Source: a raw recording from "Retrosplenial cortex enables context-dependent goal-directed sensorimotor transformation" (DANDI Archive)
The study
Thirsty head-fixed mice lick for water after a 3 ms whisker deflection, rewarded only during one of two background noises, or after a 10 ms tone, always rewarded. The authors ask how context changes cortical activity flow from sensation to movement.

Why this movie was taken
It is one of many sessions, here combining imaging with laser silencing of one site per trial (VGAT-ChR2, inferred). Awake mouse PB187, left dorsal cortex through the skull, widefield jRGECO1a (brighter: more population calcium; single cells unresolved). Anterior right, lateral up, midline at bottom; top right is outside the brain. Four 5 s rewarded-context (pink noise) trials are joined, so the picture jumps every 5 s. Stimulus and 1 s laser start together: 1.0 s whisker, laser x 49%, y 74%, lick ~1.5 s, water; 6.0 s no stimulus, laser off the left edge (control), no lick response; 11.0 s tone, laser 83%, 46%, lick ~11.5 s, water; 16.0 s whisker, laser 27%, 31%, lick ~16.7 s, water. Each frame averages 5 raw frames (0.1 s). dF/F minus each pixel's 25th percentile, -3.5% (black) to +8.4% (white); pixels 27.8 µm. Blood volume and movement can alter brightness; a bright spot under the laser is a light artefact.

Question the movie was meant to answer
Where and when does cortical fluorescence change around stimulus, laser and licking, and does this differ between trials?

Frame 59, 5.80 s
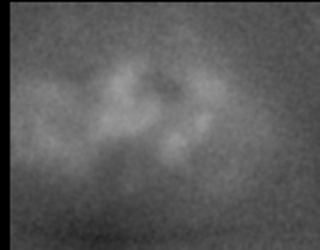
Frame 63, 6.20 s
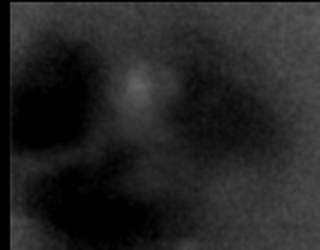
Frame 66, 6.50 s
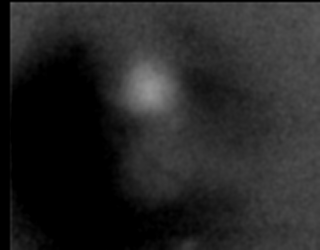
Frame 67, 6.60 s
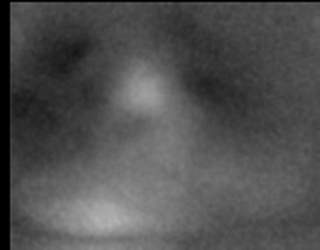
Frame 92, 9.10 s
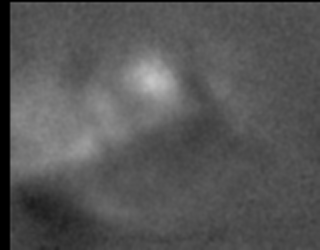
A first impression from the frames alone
Posterior cortex under constant control light falls, recovers and falls again roughly every 0.3-0.4 s. Seen with the notes: troughs at 6.2, 6.5 and about 6.9 s, with partial recovery at 6.3-6.4 s and a large reversal at 6.6 s, all while the light is on. Steady inhibition should give a sustained low. Known: awake mouse visual cortex can show slow rhythms of a few hertz. Inference: partial recruitment of inhibition may push the local network into alternating pauses and synchronous rebounds, so the control light would alter cortical state rather than just lower activity. With three troughs and 0.1 s frames, a rhythm is only a suggestion.

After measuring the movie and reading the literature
Off-brain control light makes back cortex fluctuate
While a blue laser was parked just outside the imaged brain as a supposedly neutral control, signal in the back of the mouse cortex fluctuated more than before or later in all seven such calcium-imaging trials seen (three mice), but a steady rhythm was not shown and the cause is untested.

Decisive tests are missing: no calcium-indicator mouse without ChR2 was lit at the off-brain position in these movies, and no no-laser trials or unbinned frames were available. What follows establishes a pattern, not a cause.

In one trial with neither stimulus nor lick response, the back of the cortex does fall, recover and fall again while a blue laser is parked off the left edge. Retrosplenial signal reaches the display floor at 6.2 and 6.5 s, leaps to +4.4% at 6.6 s and sinks again at 6.9 s. But the fall starts about 0.1 s before the light, outlasts it, and is partly shared across cortex. Similar swings occur without light at 9.1-9.6 s, so this trial alone proves little.

The repeat is stronger. In 7 of 7 control-light trials from three calcium-indicator mice, visual and retrosplenial fluctuation exceeds both the pre-light and late periods. It is 1.95-2.5 times that of in-brain laser trials in the same movies (permutation p 0.002-0.004), with no such difference before or after light; never-clipped pixels agree. Four of the seven trials have no stimulus.

Several results narrow the claim. Signal level falls clearly in only five of seven. Whisker cortex partly shares the control/site difference. Some in-brain sites in PB188 give similar swings. The single tdTomato trial also rises above its quiet baseline, though to smaller values (0.22-0.53 against 0.65-3.2). A rhythm is not established: intervals range from 0.2 to 0.4 s, alignment between mice is weak, and ten frames per second is too coarse.

I favour stray light weakly exciting ChR2 interneurons (about 40%), because in movie 069 suppression fades from the edge and a far anterior laser gave none, and inhibition is known to spread beyond 1 mm (PMC6892606). Vision is close behind: V1 shows time-locked 5-Hz activity to familiar stimuli (PMC8018737), shared with retrosplenial cortex (PMC12894671), and blue light can drive visual cortex without opsin (PMC11543908). Spontaneous change is about 20%, optical or vascular artefact about 10%.

The source paper uses off-brain light as its reference. Its no-opsin imaging control tests wS1 and wM1/2, and I found no mention of posterior swings; Figure 4C could show an average but was unavailable. The useful point is modest: the reference light may not be neutral in posterior cortex. This does not show that the paper's conclusions are wrong. Compare lit and unlit catch trials across sessions, unbinned, and repeat the same spot without ChR2.

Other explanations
1) The mouse sees the light; visual/RSC cortex responds with slow, time-locked activity (about 30%). FOR: familiar stimuli evoke V1 5-Hz oscillations with reduced onset firing (PMC8018737); V1 and RSC oscillate together (PMC12894671); 473-nm light drives visual cortex without opsin (PMC11543908); weak timing agreement across mice. AGAINST: in-brain light, also potentially visible, lacks a consistent effect; ambient light abolishes 473-nm responses; lighting here not established.
2) Spontaneous state change (about 20%). FOR: similar swings without light at 9.1-9.6 s; pre-light fall; PB189 is restless; in individual trials some light-free windows match (up to 13.6% in lateral visual cortex). AGAINST: 7/7, permutation p about 0.003, no control/site difference before or after light.
3) Stray light, motion, blood, beating (about 10%). FOR: tdTomato also rises from pre-light; photodilation by light alone is reported (PMC5290324, abstract only); motion registration failed, so motion is only indirectly excluded. AGAINST: tdTomato SD is 0.22-0.53 against 0.65-3.2 in calcium mice (visual, medial visual, RSC); multi-percent reversals in 0.1 s; changing anatomical patterns; laser and camera interleaved.
4) Licking/whisker responses: possible in three control trials, not the four without stimulus.

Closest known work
NEAREST: PMC6892606 (opened, passages): blue-light excitation of GABA neurons silences >1 mm beyond driven cells, with rebound after light OFFSET. Same: spread, rebound. Differs: deliberate in-brain light; no repeated rebounds during light in passages read. Left as new: raised visual/RSC fluctuation under a nominally off-brain reference beam. PMC11543908 (opened, passages): 473/594/637 nm light drives visual cortex without opsin; excitation, fibre, darkness. PMC12894671 (opened, passages): spontaneous and visually evoked 5-Hz oscillations in V1 and RSC, voltage imaging. PMC8018737 (opened, passages): time-locked 5-Hz V1 oscillations to familiar stimuli; patch recordings, no laser. PMC13313688 (opened, passages): source. Abstract only: PMC12369306 (rebound in anaesthetised V1), PMC4686123 (retinal activation by deep light), PMC5290324 (photodilation).

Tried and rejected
Regular 0.3-0.4 s rhythm: no consistent period, weak alignment, 10 Hz sampling. Consistent suppression: level falls clearly in 5/7 only. Generic blue-laser effect: not systematic at in-brain sites. Clipping: effect persists in never-clipped pixels. Purely posterior effect: wS1 partly shares it. 'tdTomato flat': withdrawn; it is small but not flat relative to pre-light. Phase-correlation motion test: failed, implausible shifts, not used. Simple edge gradient: in 069 only.
DATA PREPARATION: subtracting a fixed percentile cannot alter frame differences; black clipping hides depth and would mostly shrink swings; averaging 5 raw frames can distort or alias the apparent period but not favour control trials. Four-trial excerpts per session could be unrepresentative, and single trials cannot establish a session-wide effect.

